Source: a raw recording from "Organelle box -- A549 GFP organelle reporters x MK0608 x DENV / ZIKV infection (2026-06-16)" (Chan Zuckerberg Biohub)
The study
Live A549 human lung adenocarcinoma cells carrying one GFP organelle marker and one mCherry virus reporter are filmed with or without dengue or Zika virus, and with the replication inhibitor MK-0608 or its solvent DMSO.

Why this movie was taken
It is one of 16 fields of Zika-infected, DMSO-treated cells with this marker; companion wells are uninfected with DMSO, uninfected with MK-0608 (30 µM), and infected with MK-0608. Nobody chose it for what it shows. Top left: GFP-SEC61B (endoplasmic reticulum), maximum projection that may not span the whole cell depth. Top right: label-free phase, one plane. Bottom left: mCherry pAL17, a Zika translocation sensor; from general knowledge, not the record, such sensors are anchored in the ER and move to the nucleus when cut by viral protease. Bottom right: merge, GFP green, mCherry magenta. Four frames, at 0, 6, 12 and 18 h after the first; filming began a few hours after virus was added, dose not given. Spinning-disk confocal, 0.353 µm per pixel, fixed contrast, gamma 0.7; bright parts can saturate. No bleaching, drift or focus correction. Cells can move, divide or detach unseen between frames.

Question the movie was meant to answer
Do the ER marker, the sensor's location and the cells' shape or number change over 18 h in the Zika-infected, vehicle-treated well, and if so when and in which cells?

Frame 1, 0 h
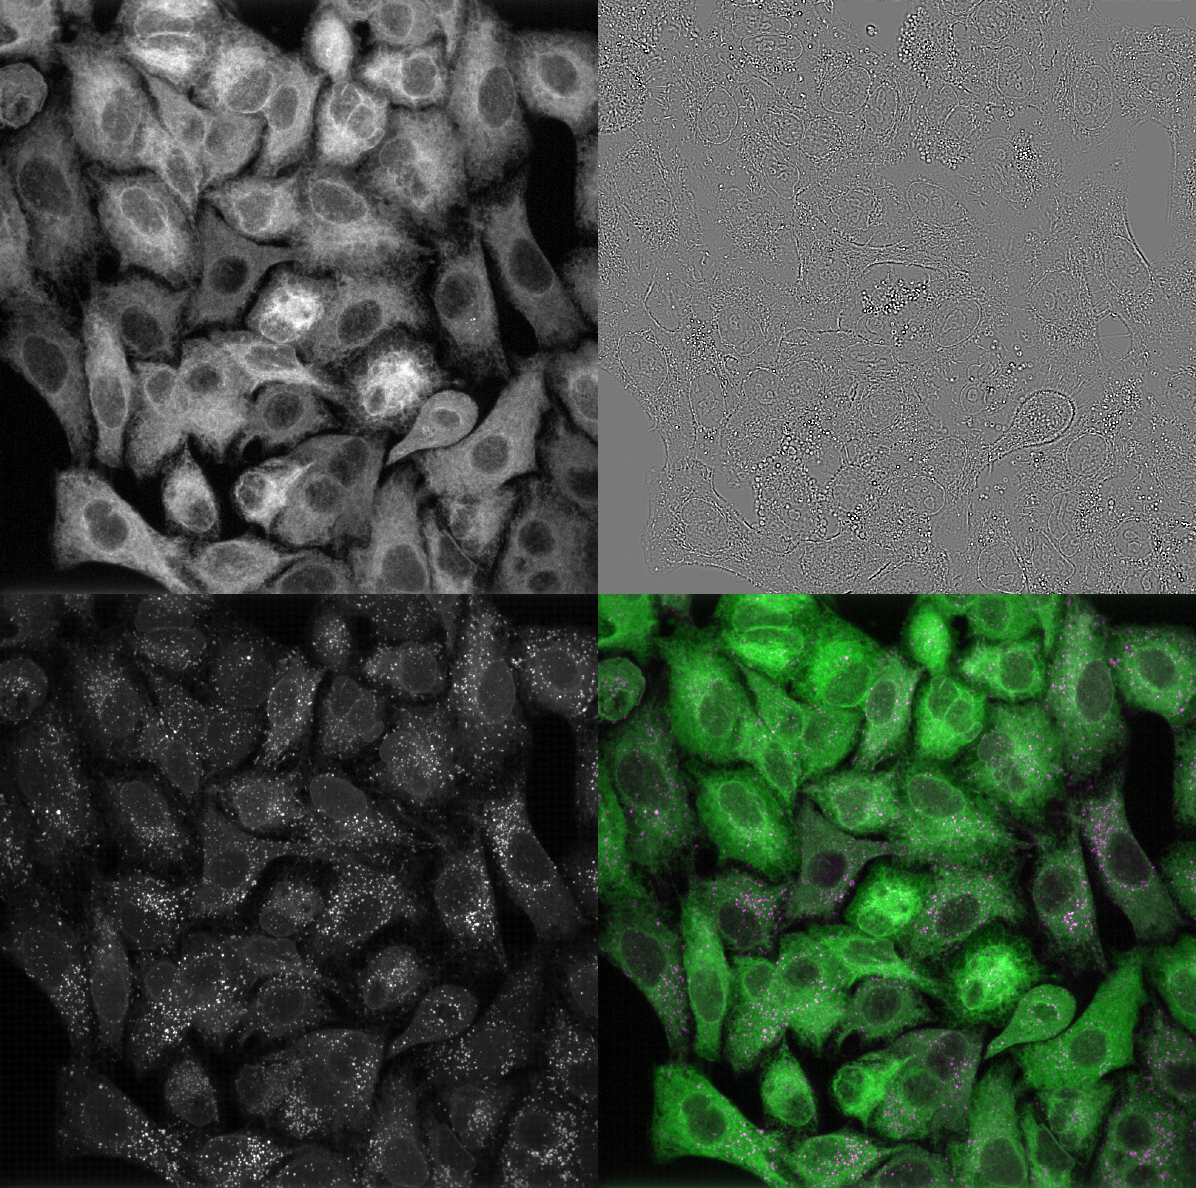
These A549 cells form a nearly confluent epithelial sheet, each with an ER continuous with its nuclear envelope. GFP-SEC61B, a subunit of the protein-translocating channel, outlines this membrane system as nuclear rims, dense perinuclear sheets and a lacy periphery. Zika depends on the ER: in other work, its RNA is translated there into a polyprotein that the viral NS2B-NS3 protease helps cut, and its nonstructural proteins fold ER membrane into replication compartments. The sensor should report that protease by releasing mCherry to the nucleus, as a similar ER-anchored reporter does in dengue infection (PMC9640912), and with only DMSO present, replication is not blocked.

For now, most cells look like a spread, adherent population before overt infection. Their nuclei are no brighter than the cytoplasm in mCherry, as in uninfected wells, so protease activity is not yet evident. The sensor appears as a faint reticular and nuclear-rim signal plus many cytoplasmic puncta. Uninfected cells carry the same puncta, so these are probably lysosomes or sensor aggregates rather than viral structures.

A few cells differ. Two near the middle of the sheet concentrate bright ER beside the nucleus, one with a lacy fringe around it; uninfected wells also contain cells with a bright perinuclear ER and lacy fringe, so thickness, expression or stress explains this at least as well as early viral remodelling. A few nuclei are already lobed or multiple, again as in uninfected cells, so some irregularity belongs to this line. A teardrop-shaped cell with a trailing tail is probably poorly spread or retracting.

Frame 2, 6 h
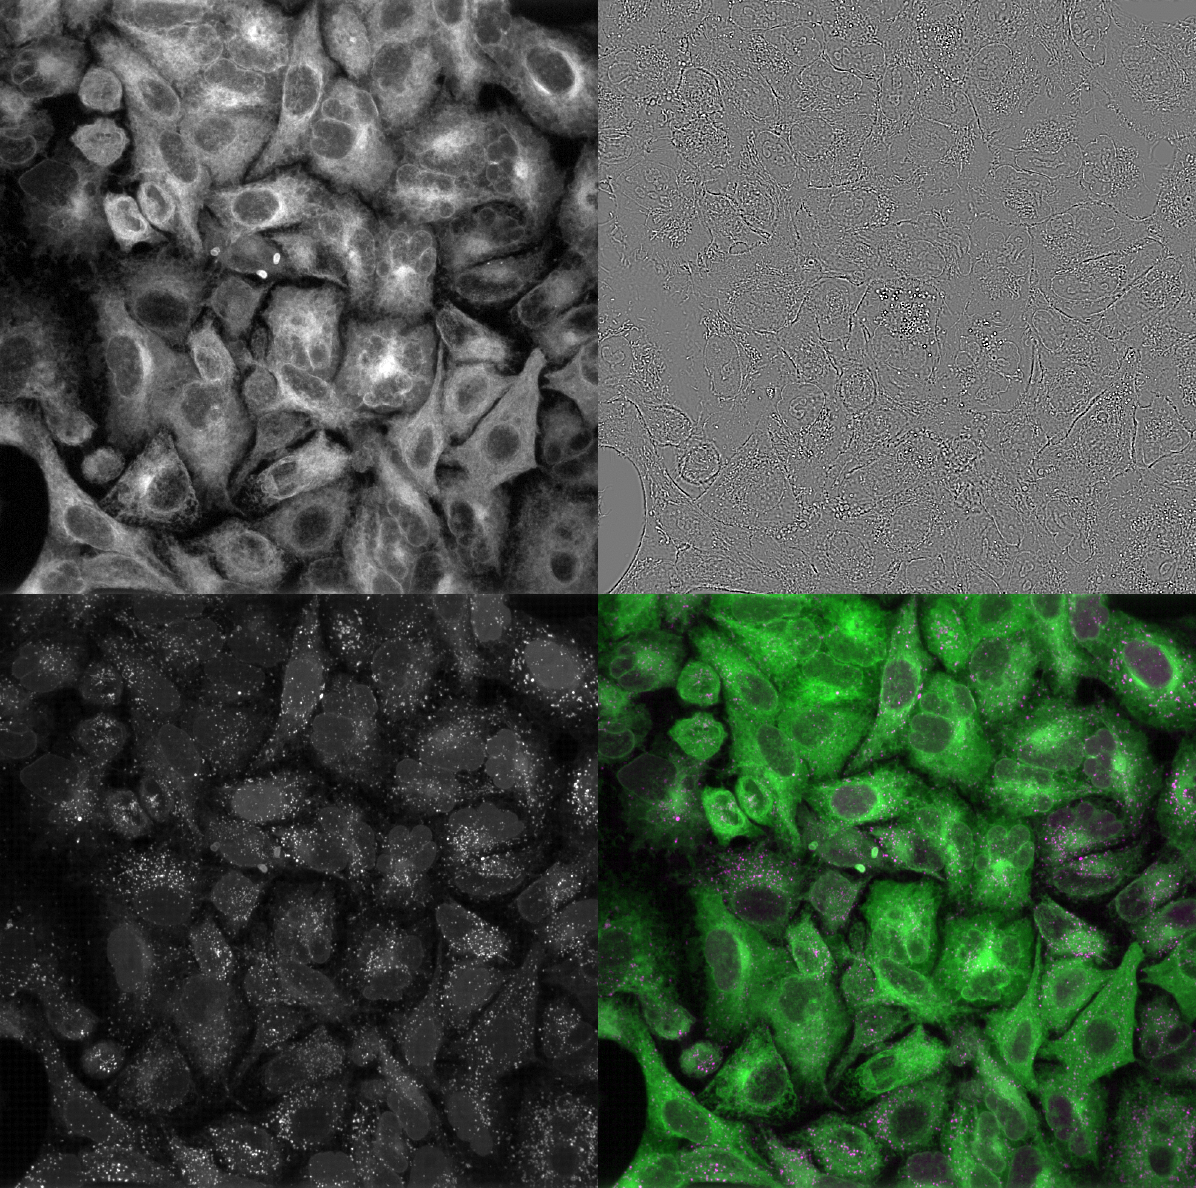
Viral protease is probably now active in a substantial minority of cells: sensor mCherry fills about a third of nuclei (13 of 43 measured) evenly above the surrounding cytoplasm, where none did so clearly at 0 h. Uninfected companion cells keep dark nuclei at this time, which supports cleavage of the ER anchor and import of freed mCherry. The filling is modest and uneven, most other nuclei remain dark, and cytoplasmic puncta persist even in converted cells.

The ER is also reorganising. More cells now gather SEC61B into a dense juxtanuclear focus, often with a radiating, diffuse edge, and several nuclei bend or split into lobes around it. In other work on A549 cells, Zika replication membranes and modified ER cluster at the microtubule-organising centre inside a vimentin cage (PMC13288479), which could press nuclei into such shapes. Another study found that ER clusters converge beside the nucleus without needing microtubules or actin (PMC10754076), so the force is unsettled, and lobed or multiple nuclei also occur without infection. One of the strongest ER foci lies among nuclear lobes with little sensor filling, so the two responses are not locked together.

The sheet remains crowded, and cells have spread into some of the bare space present at 0 h. Some small cells are rounded; two close pairs could be recent daughters, since similar pairs occur in uninfected wells. Three compact, bright bodies over and beside a dim cell are probably cell fragments; six-hour gaps prevent tracing their origin.

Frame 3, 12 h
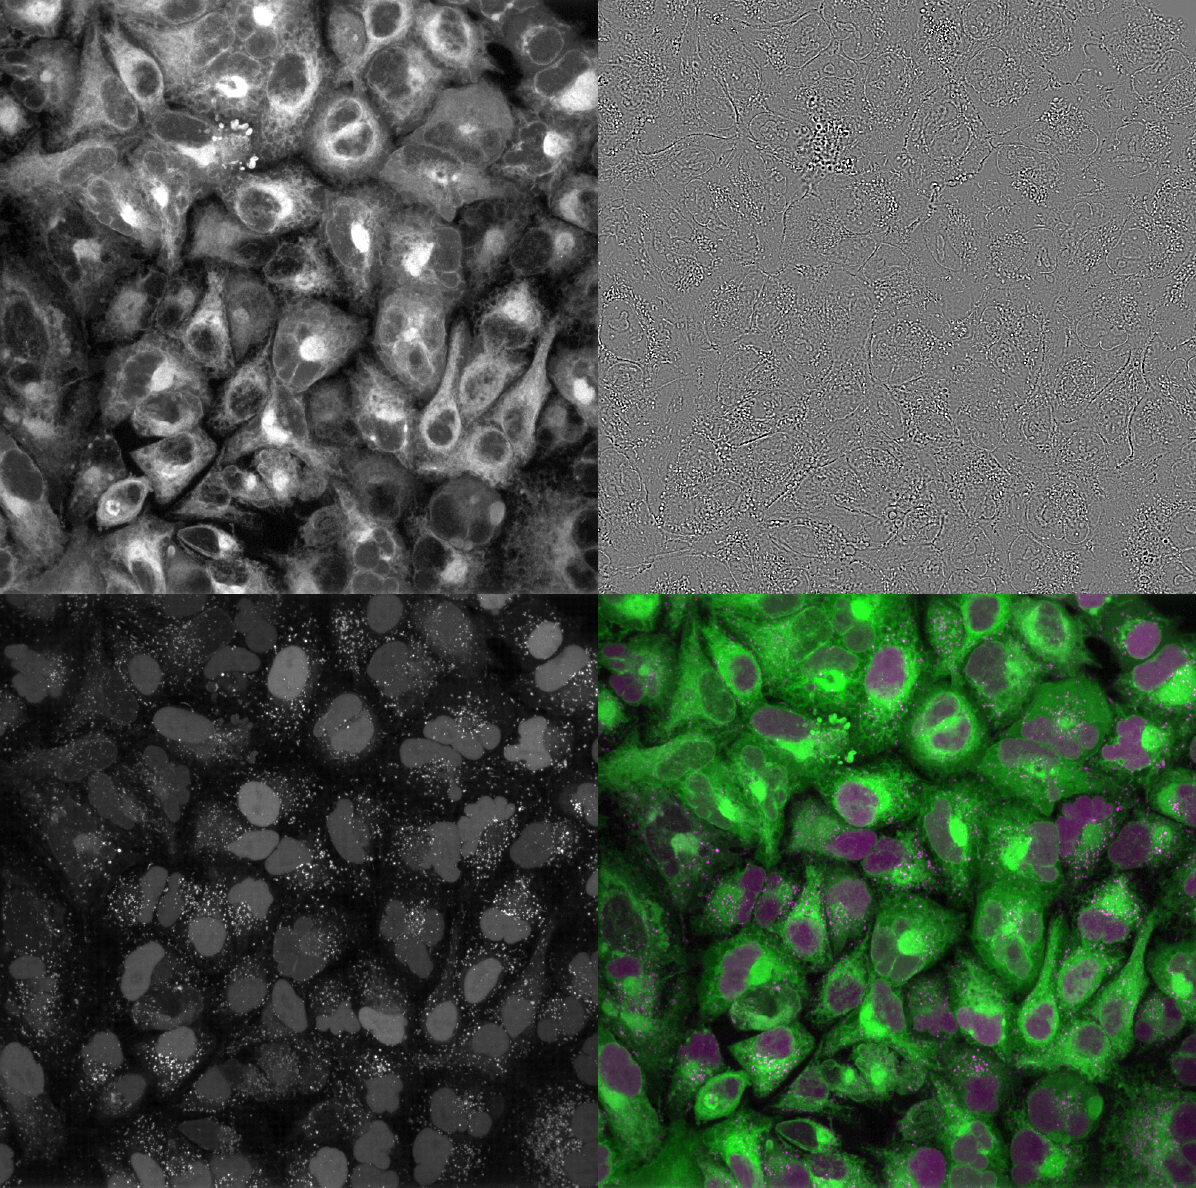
By 12 h, viral protease has probably spread its activity to most of the sheet: sensor mCherry now fills most nuclei well above the cytoplasm, with typical nuclear signal more than twice that at 6 h, while the faint diffuse cytoplasmic sensor around them falls. That opposite shift fits release from the ER and import better than brighter expression alone, and uninfected companion cells show no such filling. In the one infected, MK-0608-treated field compared, only about a fifth of nuclei have clearly filled by now, so conversion probably depends on viral replication. Brightness varies widely and a few nuclei remain dim, as uneven infection timing or sensor expression could explain; persistent cytoplasmic puncta suggest a pool that does not reach the nucleus.

The ER has changed more sharply. Many cells now pack SEC61B into a smooth, dense juxtanuclear mass, replacing the diffuse, radiating foci seen at 6 h, and nuclei curve around it. In other work, Zika concentrates ER into large perinuclear replication compartments rich in double-stranded RNA and nonstructural proteins (PMC10754076), so these masses are probably virus-remodelled ER. Stacking driven by the overexpressed marker alone is unlikely, because uninfected cells with the same marker do not develop such masses, though the marker could exaggerate them. The two responses are not strictly matched: one cell with brightly labelled paired nuclei has only perinuclear ER and a band between them.

Most cells remain attached. A cluster of bright ER fragments with coarse vesicles in phase is probably the remains of one cell breaking up; it lies against an attached cell whose converted nucleus is intact.

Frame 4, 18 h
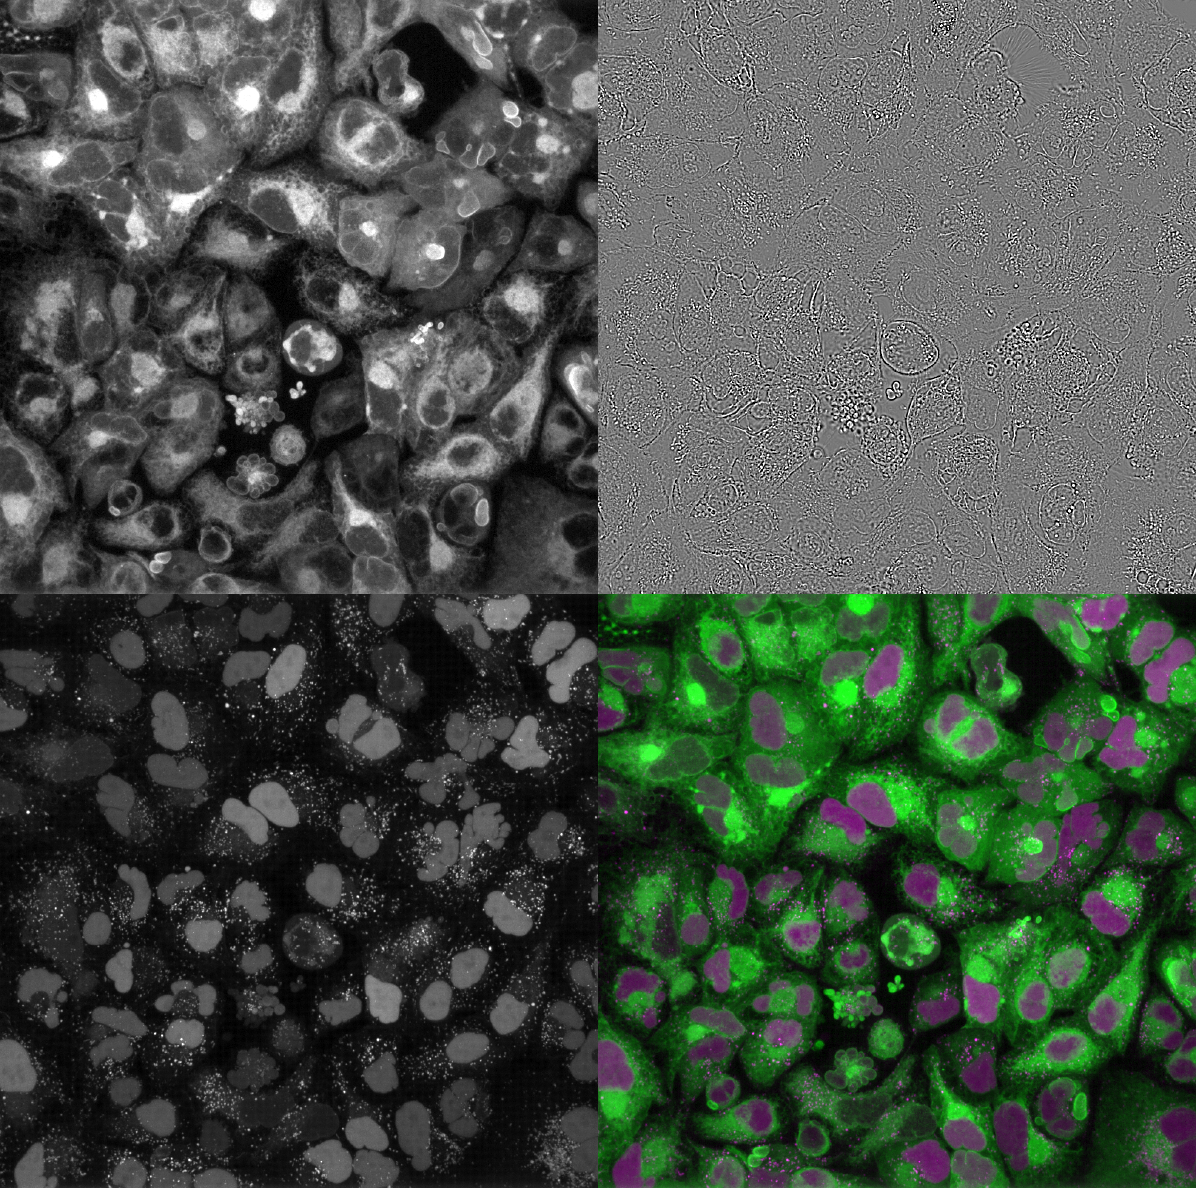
Infection has probably reached its cytopathic phase in a minority of cells, and the sheet is losing integrity. Gaps have opened in the upper part and centre, where a shrinking cell still trails retraction fibres in phase, and bare area has risen again to about a tenth of the field after falling until 12 h. Beside the central gap lie a rounded cell with bright ER bunched around a dark, indented space, either its nucleus or a vacuole, a blebbing cell coarsely vesicular in phase, and a shrunken one with a rosette of lobes. In other work Zika kills cells by apoptosis or by vacuolating, paraptosis-like death (PMC6971992), while innate RIG-I signalling protects A549 cells from apoptosis (PMC7349056); these frames cannot tell which route is used.

Most cells remain attached, and sensor mCherry is stronger in many nuclei, while the diffuse cytoplasmic signal falls further, consistent with continued cleavage, import and accumulation. The rounded cell has sensor spread through its cytoplasm and not its dark centre, perhaps because its nuclear envelope leaks or because it never converted. ER masses persist, some as compact balls within the notch of horseshoe-shaped or segmented nuclei. The paired-nuclei cell still survives without such a mass, so conversion, ER packing and death remain only loosely coupled.

Several newly rim-bright SEC61B outlines enclose sensor-filled lobes of segmented nuclei, so they are probably folded or thickened nuclear envelope. A few similar bodies lack sensor and may be swollen ER or debris. Uninfected companion fields close their gaps by now and show neither ER masses nor comparable blebbing clusters, which supports Zika as the cause, although only one well per condition was compared.

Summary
Zika translates and replicates its genome on the host ER, and its protease should cut the ER-anchored sensor there, freeing mCherry to enter the nucleus. At 0 h the A549 cells had mostly diffuse, reticular ER, with the sensor in faint ER and cytoplasmic puncta and no clear nuclear filling. By 6 h about a third of nuclei had filled modestly with mCherry, and more cells gathered SEC61B into diffuse juxtanuclear foci. By 12 h most nuclei were clearly filled while diffuse cytoplasmic sensor fell, and many cells held smooth, dense ER masses with nuclei curved around them. Both responses first appear at 6 h, so six-hour sampling cannot say which begins first; smooth ER masses and widespread filling come together at 12 h. By 18 h nuclear mCherry was stronger still in many cells, some ER masses were compact balls, and several cells had rounded, blebbed or fragmented beside new gaps. Most cells remained attached, so widespread conversion preceded most visible death. Uninfected companion fields show none of the nuclear filling or ER masses, and the one infected, MK-0608-treated field compared shows later filling and fewer, smaller masses. Replicating virus is therefore the probable cause, although neither viral proteins nor RNA were imaged.

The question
Largely answered for the sensor and ER. Nuclear filling appears in about a third of nuclei at 6 h, in most at 12 h, and strengthens by 18 h, with some nuclei still dim; uninfected fields, with either DMSO or MK-0608, show essentially none at any time. The ER marker changes from diffuse foci at 6 h to dense masses in many cells at 12 and 18 h, again absent from uninfected fields. With MK-0608, about a fifth of nuclei in an infected field were filled at 12 h and over half at 18 h, so the response there was delayed and weakened rather than abolished. Cell shape changes mainly at 18 h, when a minority round up or bleb, although one cell was already fragmenting at 12 h. Bare area fell from roughly 14% to 6% by 12 h, then rose to about 10%, whereas two uninfected vehicle fields closed to about 1% or less. A net change in cell number is not established: no exact count is possible with lobed nuclei, and six-hour gaps hide division and detachment. The comparison rests on one well per condition, with one or two fields each.

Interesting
1. Nuclei become notched, horseshoe-shaped or segmented around ER masses, especially at 12 and 18 h. In A549 cells, asymmetric clustering of Zika replication membranes was reported to need microtubules (PMC13288479), but another study found ER clusters moving without microtubules or actin (PMC10754076), so the deforming force is open. Some lobing was present at 0 h and in uninfected cells. Imaging centrosomes, microtubules, lamin and double-stranded RNA, with brief microtubule disruption, would test this.

2. What is probably the same paired-nuclei cell at 12 and 18 h has strong nuclear sensor signal but no compact ER mass. Protease activity may not suffice for ER packing, or failed cytokinesis may alter ER organisation. Confidence is low from one cell; frequent imaging and per-cell scoring of nuclear number, sensor and ER would help, as would expressing protease alone.

3. Rim-bright SEC61B bodies appear around 18 h and are of two kinds. Several enclose sensor-filled nuclear lobes, so they are probably nuclear envelope that has folded, thickened or gained ER membrane around herniating lobes. Others contain no sensor and could be swollen ER or engulfed fragments of dying neighbours. Lamin, plasma-membrane and lysosome labels with z-stacks, or correlative electron microscopy, would distinguish these.

